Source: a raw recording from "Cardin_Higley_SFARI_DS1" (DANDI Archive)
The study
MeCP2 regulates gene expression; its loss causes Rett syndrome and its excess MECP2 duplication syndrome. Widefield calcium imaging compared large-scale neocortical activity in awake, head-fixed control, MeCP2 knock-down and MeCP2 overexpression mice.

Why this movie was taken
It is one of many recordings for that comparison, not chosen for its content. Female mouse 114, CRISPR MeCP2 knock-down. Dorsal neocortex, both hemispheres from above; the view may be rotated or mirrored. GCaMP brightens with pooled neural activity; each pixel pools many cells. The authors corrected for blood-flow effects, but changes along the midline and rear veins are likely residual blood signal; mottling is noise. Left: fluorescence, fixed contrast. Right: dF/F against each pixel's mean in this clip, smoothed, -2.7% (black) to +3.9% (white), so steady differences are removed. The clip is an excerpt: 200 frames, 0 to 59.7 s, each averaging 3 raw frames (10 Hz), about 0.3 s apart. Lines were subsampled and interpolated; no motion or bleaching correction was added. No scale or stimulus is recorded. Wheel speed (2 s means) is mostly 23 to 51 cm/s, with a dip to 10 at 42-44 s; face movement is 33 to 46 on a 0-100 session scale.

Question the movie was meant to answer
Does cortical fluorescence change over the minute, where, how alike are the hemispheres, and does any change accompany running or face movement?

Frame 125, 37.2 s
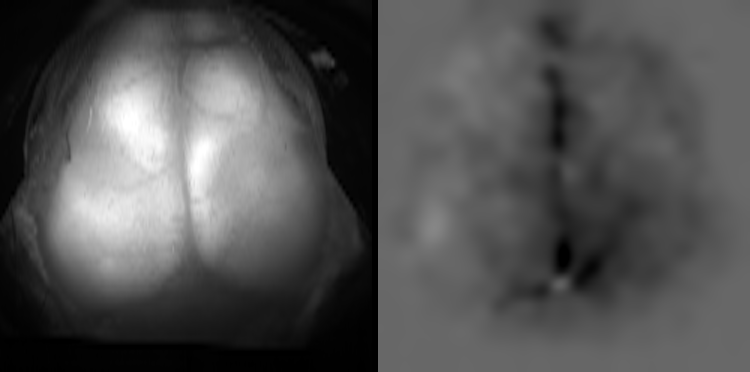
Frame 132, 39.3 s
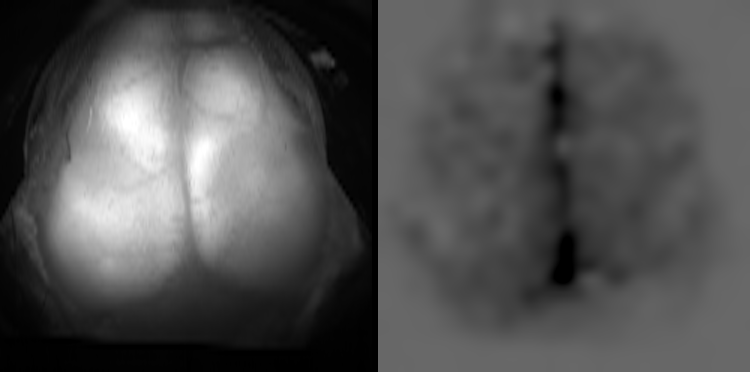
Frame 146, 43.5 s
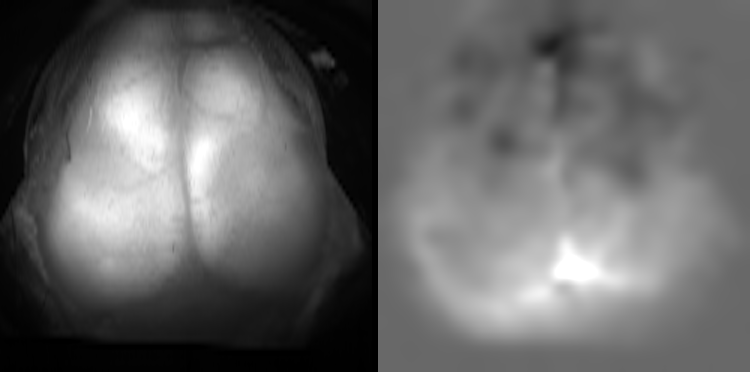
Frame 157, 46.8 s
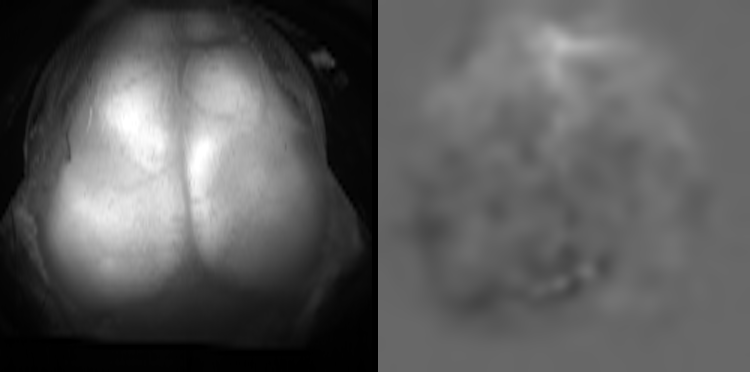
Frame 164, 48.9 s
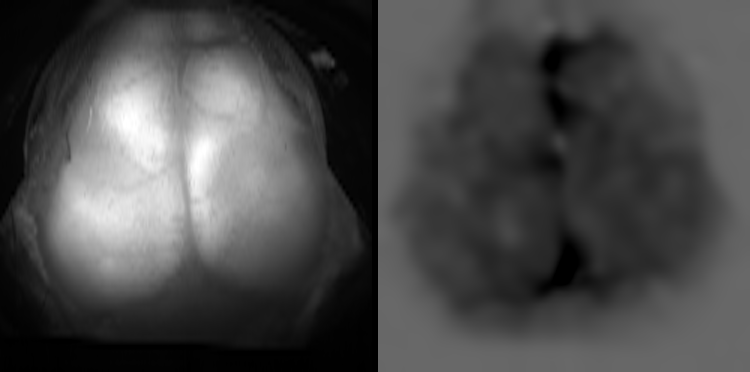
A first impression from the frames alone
Paired cortical patches dissociate from the front-dark, rear-bright venous pattern. Seen: at 42.6 s mirror-image dark patches lie in middle cortex while the frontal midline is below range and the rear sinus is bright. At 43.5 s only small focal dark remnants stay in both hemispheres. At 44.1 s the frontal midline is again below range and the rear is even brighter, but the paired patches are gone. The 10.2 and 24.3 s surges also darken the front without these patches. Inference: the movie contains its own partial control, because the venous or tilt pattern can occur without the patches. They are therefore the best candidate for a local neuronal fall, perhaps lost limb drive while the wheel averages 10 cm/s. Caution: the broad rise at 44.1 s could mask a remaining dip.

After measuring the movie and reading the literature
Limb cortex dims when the mouse slows
In one running mouse, a mirror-image pair of patches in the middle of the cortex dimmed at all six sharp slowings seen in two one-minute clips, as expected if limb cortex loses its running-related activity, although the neural cause was not tested.

The tests that would settle cause could not be run: there is no calcium-independent channel, no atlas registration, no raw wheel trace and no running control. What follows concerns one mouse.

As she slowed from about 43 to 10 cm/s, two mirror-image patches in medial-middle cortex dimmed by about 2%. Relative to neighbouring cortex the dip reaches -1.45%, and no other run in the clip passes -0.6. None of the five other rear-surge runs carries it. After subtracting the main spatial patterns of the rest of the clip, the patches remain beyond residuals elsewhere. They partly persist under the broad brightening at 43.5-44.1 s, so their apparent loss is largely masking.

In a second clip of the same mouse, all five sharp slowings show the dip, giving six of six. Those five occur with the rear sinus bright in two, dark in two and neutral in one, which separates the patches from the venous pattern better than the main clip can. Contrast there follows wheel speed with r 0.88.

Several measurements limit this. None of six milder slowings passes the cut, which I chose after seeing the data. Seven of 23 other bins in the second clip also dip; most follow gradual slowing or a stop, but one, with a rear surge, has no slowing. Other mice give two of six with unaligned regions. In the main clip the speed correlation falls to 0.34 without one bin, and in the second clip speed and face movement correlate 0.94.

Could processing have made it? Three-frame averaging, line subsampling and smoothing blur timing and edges but should not create a paired, speed-locked dip. The excerpt's mean comes mostly from running, so 'dark' means below running level, not below rest. A median baseline and the left panel give the same contrast, though both share the authors' corrected images. In-plane motion predicts about 0.01%; tilt and defocus are unmeasured, and an imperfect blood correction is possible.

The patches and their link to sharp slowing are seen. That they are limb cortex, and that neurons lost running drive, is inferred. The frontal dark region also follows speed, so it need not be purely venous as the first reader assumed.

The biology is established: limb cortex raises firing and calcium signal through running (PMC7556878), and S1 is most active in steady walking (PMC10120783). That last study found activation maintained at spontaneous stopping, but its windows differ, so nothing about MeCP2 follows. No source paper was found.

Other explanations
1. Arousal or facial-movement drop rather than limb drive (about 18%): for, face falls with speed and cannot be separated; against, focal limb-like territory.
2. Residual blood signal or imperfect haemodynamic correction (about 12%): for, limb-area arteries dilate selectively with running (PMC7556878) and venous swings are large; against, contrast falls from -0.43 to -1.45 in 1.2 s and does not depend on rear-sinus sign. Not excluded without the second channel.
3. Motion (about 3%): in-plane shift predicts under a hundredth of the effect. Counter-measurement: an earlier intensity-based fit explained 57-74% of contrast and lowered speed r to 0.54 in both clips; it absorbs real brightness changes. Structure-based shifts explain 6-10% and leave r 0.66 and 0.81. Out-of-plane tilt or focus is untested.
4. Venous surge pattern (about 2%): 0 of 5 other main-clip surge runs and 4 of 9 in rec_16170857 carry a dip; 3 of those 4 coincide with slow bins (0, 7, 11 cm/s), 1 does not (f36-37).
The reader's view of the dark frontal midline as purely venous or tilt is doubtful: it correlates with speed in both sessions (0.67, 0.84).

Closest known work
Nearest: PMC7556878 (opened, passages): in mouse forelimb/hindlimb S1, firing and gamma power rise during voluntary locomotion and are sustained, and GCaMP photometry rises with running. Same: limb S1 driven by running. Differs: electrophysiology and photometry, not a cortex-wide map of brief slowings. What is left is only a map of the reverse transition in one knock-down mouse.
PMC10120783 (opened, passages): widefield calcium in walking; S1 nodes most active in steady walk relative to rest. Differs: increases maintained at spontaneous stopping; cortex-wide drop at motorised stopping.
PMC10592480 (opened, passages): widefield activity aligned to locomotion onset and offset; mainly correlation and variance; a hindpaw region is named in the caption of its locomotion-aligned figure (not viewed).
PMC10278990 (opened, passages): two-photon calcium in forelimb S1 rises in running, though some units do not.
PMC10097678 (opened, passages): passive forelimb displacement maps to fS1 and M1; no running.
PMC5883328 (abstract only): running and arousal effects depend on modality.

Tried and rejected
Intensity-based shift fit: confounded with real brightness changes, replaced by a high-pass structure fit with a synthetic control. Raw patch signal against speed in the main clip: no correlation, so a surround-referenced contrast was needed. All slowings of at least 8 cm/s as one class: only 1 of 5 (main) and 5 of 7 (rec_16170857) dip, so the claim was narrowed to sharp slowings. Extension to other mice: 2 of 6, not claimed; regions were not aligned, and rec_16170890 dips through long rest with an equally high correlation one bin late (0.77). First registration script failed on an unsupported option. No MeCP2 widefield paper found.

